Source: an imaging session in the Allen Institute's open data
# Cells that stayed bright after the laser, and a neuron that did not need to learn

A cortical neuron clears the calcium from a burst of spikes quickly. In the motor cortex of this mouse, most responses to a brief laser stimulus had fallen by half within a third of a second. But 26 of 177 cells at some point did something else. They jumped to a high level of fluorescence and stayed there for tens of seconds or minutes, and six were still bright when the recording ended. Sustained activity in motor cortex invites talk of memory and reverberating circuits. Here the likelier guess is injury by the light.

Earlier that afternoon, the same patch of cortex had produced another result that is easy to misread. One neuron controlled a water spout, and the mouse was rewarded on all 76 completed trials while the task was made steadily harder. Yet the neuron hardly changed until the last few minutes. It was so active to begin with, and the bar so low, that its resting activity would have earned nearly every reward.

## The circuit and the experiment

The cells lay about 100 micrometres deep in primary motor cortex, nominally at the top of layer 2/3, in a seven-month-old female mouse. Neurons in this layer combine sensory and other long-range input with local excitation, and they feed the deeper neurons that send commands out of the cortex. The mouse carried a calcium indicator and the light-gated channel ChRmine in cells with a history of expressing the glutamate transporter VGLUT2. It had also received a virus that puts a second indicator, jGCaMP8s, into neurons of any type. Most recorded cells were probably excitatory, like most cortical neurons, but none was individually identified.

The session had three main parts. First, 22 hand-picked cells were followed for four minutes of rest. The same cells were then followed for 14 minutes of a brain-computer interface task. At the start of each trial the spout withdrew and a tone sounded. The fluorescence of one cell, the conditioned neuron, then set how fast the spout stepped back towards the mouth. If it covered 6 millimetres within 10 seconds, a lick released water. The next trial could not begin until the neuron had fallen quiet.

Finally, for 42 minutes, an infrared laser delivered 1,188 brief stimuli, one every 2.1 seconds, to 200 different target patterns. A larger set of 177 distinct cells, probably the laser's targets, was watched during this block. It did not include the conditioned neuron. Which cell each stimulus hit is unknown, and stimulus times are inferred from the rhythm of the responses.

Other work sets the expectation. Mice doing this task usually raise the conditioned neuron's activity within tens of trials, while most of its neighbours change little (Daie et al., 2026, bioRxiv preprint, PMC12991118). All measurements below come from this one session, and the mouse's earlier training is unknown. Activity is given as the percentage by which a cell's fluorescence exceeded its own baseline.

## Stimulated cells respond for a moment, or for minutes

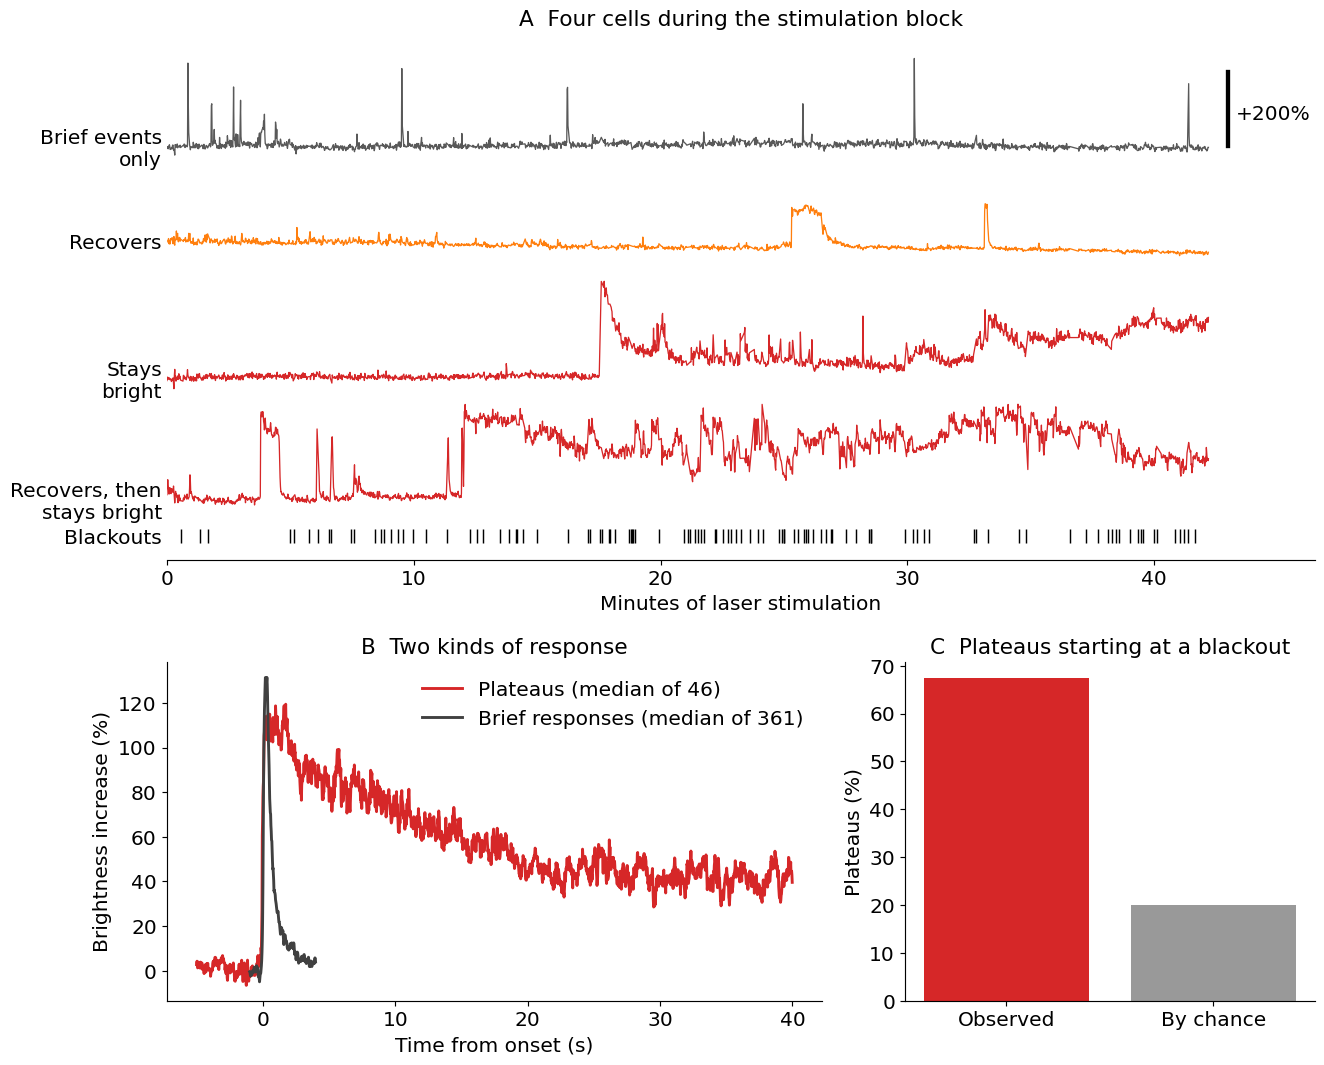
The ordinary response to the laser was sparse and short. About 32% of the 921 stimuli that could be assessed were followed by a large, sharp rise in at least one cell, against 8% of comparable moments between stimuli. In 83% of those cases only one cell responded that strongly. These rises typically peaked about 130% above baseline and halved in 0.3 seconds. This is what would be expected if ChRmine drove a short burst of spikes in a targeted cell, though weaker spread to other cells would have gone unseen. Responses grew rarer, from 40% of stimuli in the first quarter of the block to 24% in the last, but events between stimuli declined as well.

The plateaus began at a similar height but lasted far longer (panel B). A plateau here means a rise of at least 30% that held for 20 seconds. There were 46, in 26 cells, or 15% of those watched. The median plateau averaged 77% above baseline over its first ten seconds and took 25 seconds to fall by half, roughly 80 times longer than an ordinary response. Twelve took more than a minute.

The cells met different fates (panel A). Some decayed smoothly. Some held a flat level and then dropped back within seconds. Eleven had more than one plateau. Six finished the block at 1.7 to 2.7 times their starting brightness, while the median cell had faded to 0.92 times.

Plateaus were local events. When one began, the median change in all the other cells was zero, and typically just one other cell rose appreciably. A shift of focus is an unlikely cause, since that should darken cells about as often as it brightens them. Abrupt, lasting falls of the same size were almost confined to cells that also had plateaus.

Bright cells were affected most often: 13 of the brightest 45, against 4 of the dimmest 87. Heavy expression of indicator or channel may make a cell vulnerable, but a plateau is also easier to see in a bright cell. During the task, before any stimulation, a few cells had runs of bursts lasting about 20 seconds, so some of the shorter plateaus may be normal firing.

## The long responses may be injuries

The best clue to the plateaus came from a fault in the recording. On 107 occasions the signal from every cell went flat, typically for 2.2 seconds. Of these blackouts, 106 began within the half-second around a laser stimulus. They look like the light detector shutting itself off after an overload, which would mean that some stimuli produced an unusually intense flash.

Plateaus clustered at these moments. Of the 46, 31 began during or immediately beside a blackout, where chance predicts 9 (panel C). The remaining 15 were similar in size and duration, so plateaus were not simply a product of the detector restarting. Eleven of those 15 began in the half-second around a stimulus, where chance predicts 4. Most plateaus were thus tied to the laser, and more than half to the stimuli that also blinded the detector.

Other work shows that focused, ultrashort laser pulses can raise calcium in cultured cells without any light-gated channel (Day et al., 2006, PMC2324058). It also shows that light damage can make mouse brain tissue itself more fluorescent (PLoS One, 2014, PMC4208781).

The most economical guess is that some stimuli briefly breached a cell's outer membrane or its internal calcium stores. Calcium would then pour in faster than pumps could remove it. A cell that resealed would recover, perhaps abruptly, and one that did not would stay bright. In the cells that never recovered, some of the glow might come from damaged material and not from calcium.

This session cannot prove that account. It holds no voltage measurements or later images of the cells, and prolonged firing after strong depolarisation remains possible. The blackouts do not rule this out, since a heavily labelled cell might both flash brightly under the laser and be driven hardest by it. Whatever the cause, up to one watched cell in seven was pushed for a time far outside its usual behaviour by a procedure meant only to probe it.

## The conditioned neuron could have won at rest

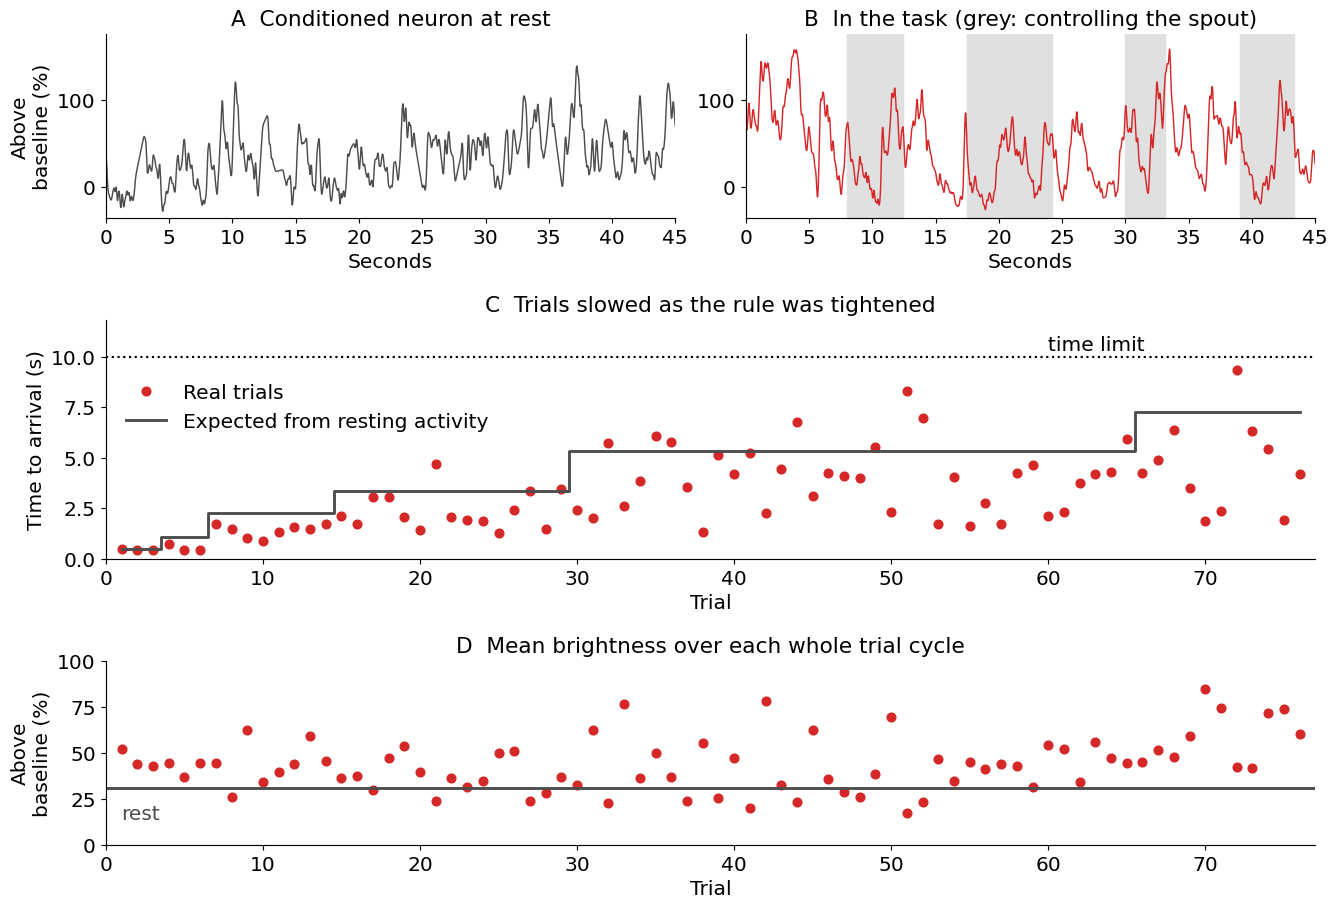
Even at rest the conditioned neuron produced one burst after another. The threshold for moving the spout was also set near its quietest level, well below the resting median that Daie and colleagues use. The neuron therefore spent 89% of rest above that threshold, and 91% of the task.

The first three trials each took about 0.4 seconds. The rule was then tightened five times, until full spout speed required 22 times more fluorescence above threshold than at the start. The mouse never failed, but the median journey lengthened to 4.3 seconds.

The neuron's fluorescence and the rule together predict each real journey to within a median of 0.15 seconds, so it is possible to ask what its resting activity would have achieved. That activity would have delivered the spout in time on virtually every attempt under the first five rules, and on 87% under the hardest.

The neuron did do more in the task. It averaged 45% above baseline, against 31% at rest, and real trials were correspondingly quicker: 4.1 seconds against an expected 5.3 under the longest-used rule. But the extra activity was present from the first trials and was barely concentrated in the moments that counted. The neuron averaged 48% while it controlled the spout and 44% when it did not. Under that same rule, activity taken from random moments of the task would have delivered the spout in 4.0 seconds. Across the first 65 trials its mean level showed no trend (rank correlation −0.03).

The last 11 trials are the evidence on the other side. The neuron rose from 42% to 57% above baseline, while the median cell dimmed slightly, and trials barely slowed despite the hardest rule. This might be the start of learning. However, the neuron's quiet level rose along with its peaks, two other cells brightened more, and the image had shifted shortly beforehand. The mouse may also have been losing interest. It licked a median of 13 times per reward early on, and eight times in these trials.

A likely explanation for the long flat stretch is that nothing pressed the circuit to change. No trial failed, and more activity had a cost, because the next trial waited for the neuron to go quiet. That wait, including drinking, lasted a median of 3.1 seconds and once 31 seconds. It took up half of the task.

## The neuron answers the spout's withdrawal before the tone

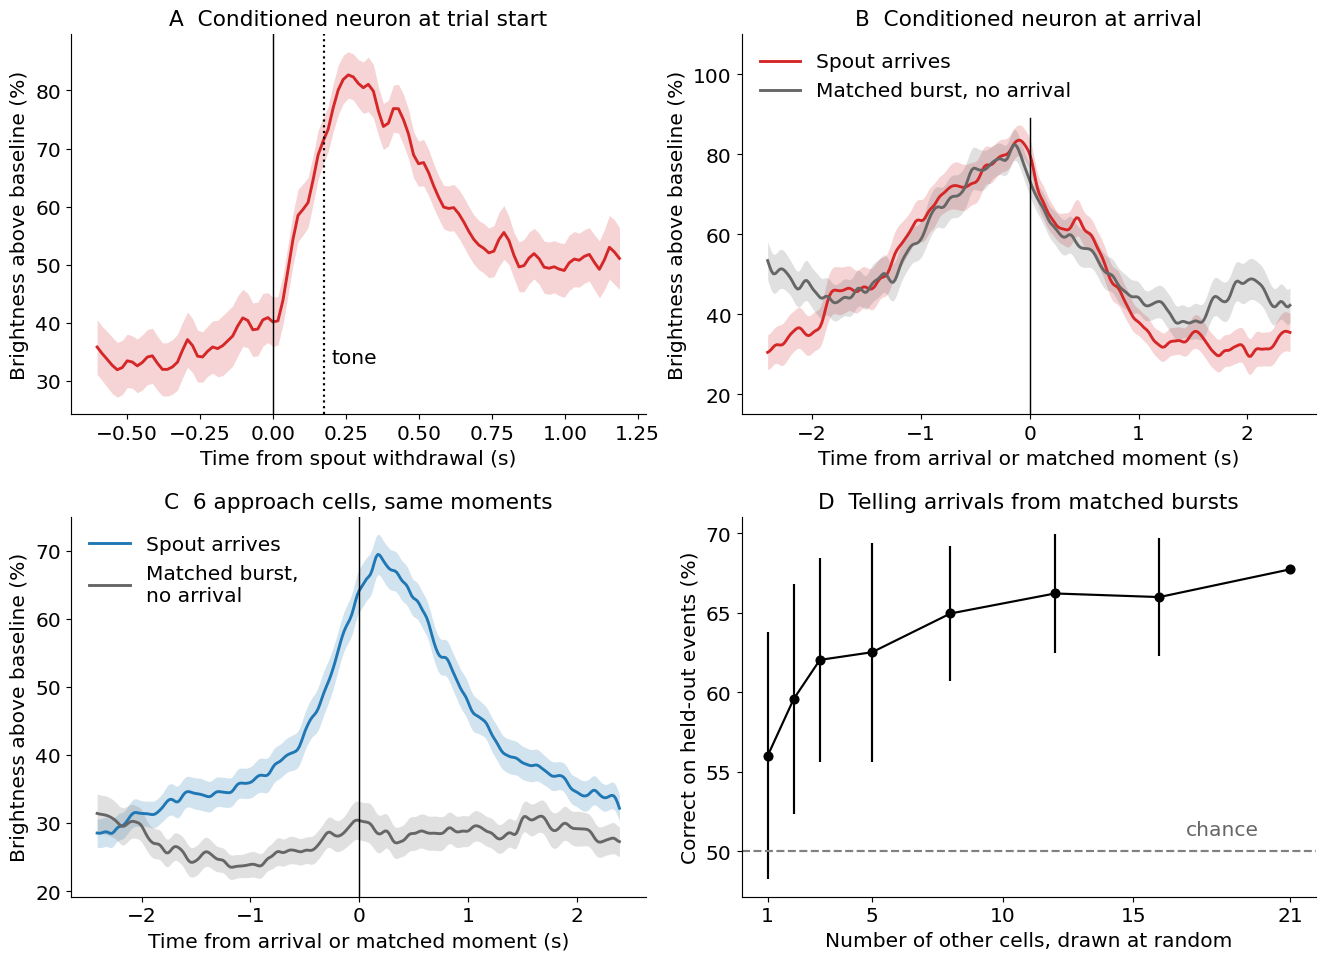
The conditioned neuron did have one sharply timed response (panel A). Within about a tenth of a second of the spout starting to withdraw, its fluorescence climbed, rising from about 40% to a peak of about 80% above baseline. The tone came 0.18 seconds after withdrawal, by which time much of the rise had happened. The neuron rose on 60 of 76 trials, and the response was the same size in both halves of the session.

Fifteen of the 22 cells rose within half a second, but only three, including the conditioned neuron, clearly led the tone. The conditioned neuron's response was the largest, averaging 38 percentage points against 10 for the median cell. It is too abrupt to be just a rebound from the silence required nearly two seconds earlier.

The speed suggests sensory input, from the sound of the motor or contact with the whiskers, or else a quick reflex movement. The neuron also rose by 26 points around isolated licks that earned nothing, so it may be concerned with events around the mouth generally. The response had largely faded within a second. It could carry much of a half-second trial but little of a four-second one.

Daie and colleagues deliberately chose conditioned neurons with weak responses at trial start, so that mice would have something to learn. This neuron was the opposite case, which may be part of why it behaved differently.

## Six other cells rise as the spout arrives and licking begins

The conditioned neuron is bound to be active just before the spout arrives, because its activity is what brings the spout. A more revealing comparison is between 62 real arrivals and 62 bursts of the same size and shape that brought no arrival (panel B).

For a second after either kind of burst the conditioned neuron declined in much the same way, so what looks like suppression by reward is mostly the natural end of a burst. By two seconds it sat about 15 points lower after an arrival, so drinking may add a modest dip. The four cells most closely correlated with it at rest were about equally active in the run-up to both kinds of event.

Six of the 21 other cells did distinguish them (panel C). In the last half-second before arrival these approach cells averaged 53% above baseline, against 28% during matched bursts and 29% earlier in the journey. They climbed steeply over the final three-quarters of a second, peaked about 0.2 seconds after arrival, and subsided within two seconds, as licking did. The rise appeared in both fast and slow trials, so it followed the arrival more than the time since the tone.

This signal cannot be separated from the act of reaching for water. On 36 of the 62 trials the tongue touched the spout before its journey was complete. On the other 26 the cells still reached 44%, but contact followed a median of only 0.11 seconds after arrival. The later the first lick, the weaker the cells' activity (rank correlation −0.44), and on the 13 trials with the latest licks they reached just 36%. Isolated, unrewarded licks also raised them, from 24% before contact to 38% after it. The cells may be preparing or reporting movements of the mouth, although sensing the spout in the whiskers or anticipating water could look much the same.

The signal was modest and concentrated in a few cells (panel D). On held-out events, one randomly chosen cell told arrivals from matched bursts 56% of the time, where guessing gives 50%. Three cells reached 62%, eight reached 65% and all 21 reached 68%. The most promising single cell, chosen without hindsight, reached about 60%. Adding cells probably helps little because the informative ones fluctuate together. Nor did the population track the whole journey well: all 21 cells together predicted only 3% of the variance in spout position, whereas elapsed time alone predicted a third or more.

## The groups seen in the task already exist at rest

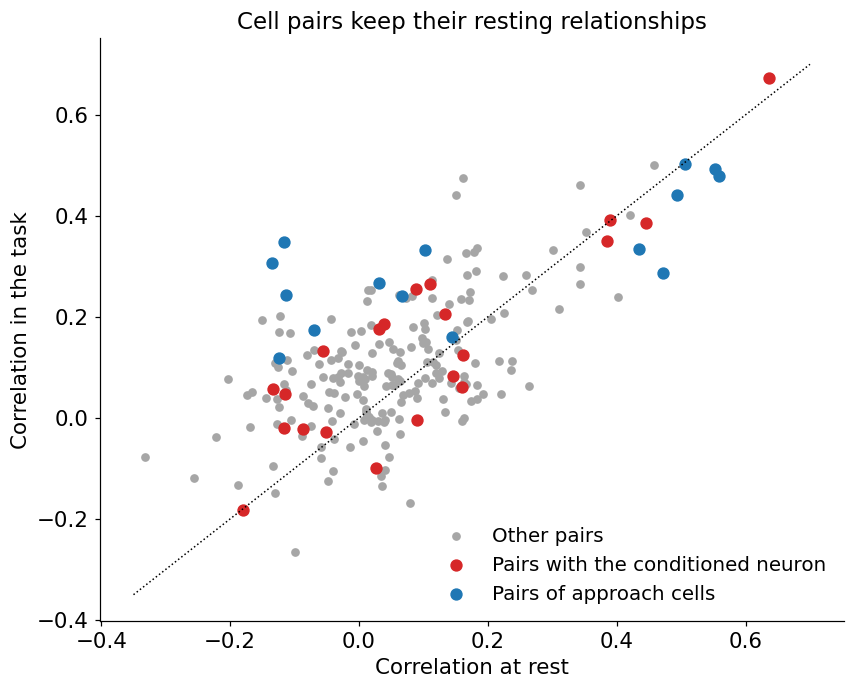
Cells that fluctuated together in the task had mostly done so beforehand. Across all 231 pairs, the pattern of correlations at rest matched the pattern in the task with a coefficient of 0.66. Shuffling the cells' identities rarely gave more than 0.19. The average pair was only weakly correlated, at 0.06 during rest and 0.12 during the task.

Two groups stood out. The conditioned neuron had one close partner, correlated with it at 0.64 during rest and 0.67 in the task, and three looser partners at about 0.4. Separately, four of the six approach cells were already correlated with each other at 0.43 to 0.56 during rest. Their resting correlations with the conditioned neuron lay between −0.13 and 0.11. The division between the cells that accompanied the command and those that accompanied drinking was therefore in place before the day's first trial.

The task did add something. The other two approach cells were unrelated to those four at rest and became correlated with them, at 0.12 to 0.35, during the task. A shared response to the spout or to licking would be enough to do that, without any change in synapses.

The match was just as good (0.69) without the fluctuation common to all cells, and nearly as good (0.61) with measured brain motion removed. In the task, motion explained a median of 5% of a cell's variance, but 10 to 22% in five of the six approach cells, as might be expected of cells active when the mouse moves. Shared inputs, perhaps reporting movement or arousal, or local connections are the probable source of the groups. Stray light from nearby fibres could also inflate some pairs.

## One trial leaves little trace on the next

With the changing rule allowed for, the conditioned neuron's effectiveness on one trial did not predict its effectiveness on the next (rank correlation −0.05, 69 trials). Neither did the length of the wait between them (−0.06), nor the neuron's own level just before the spout withdrew (−0.01). Small effects could have been missed, and with no failed trials the effect of an error could not be seen.

The required silence did not give trials a common starting point. It ended 1.8 seconds before the spout withdrew, and by then the neuron's level varied as widely as at any other time. The likelier reason for the independence is that its bursts were short-lived: its level at one moment said nothing about its level two seconds later. Each trial brought a quick response to the spout's withdrawal and then an irregular run of bursts, much like those the neuron made at rest. In this session those bursts were enough to bring the water, and a largely separate group of cells became active as the mouse reached for it.

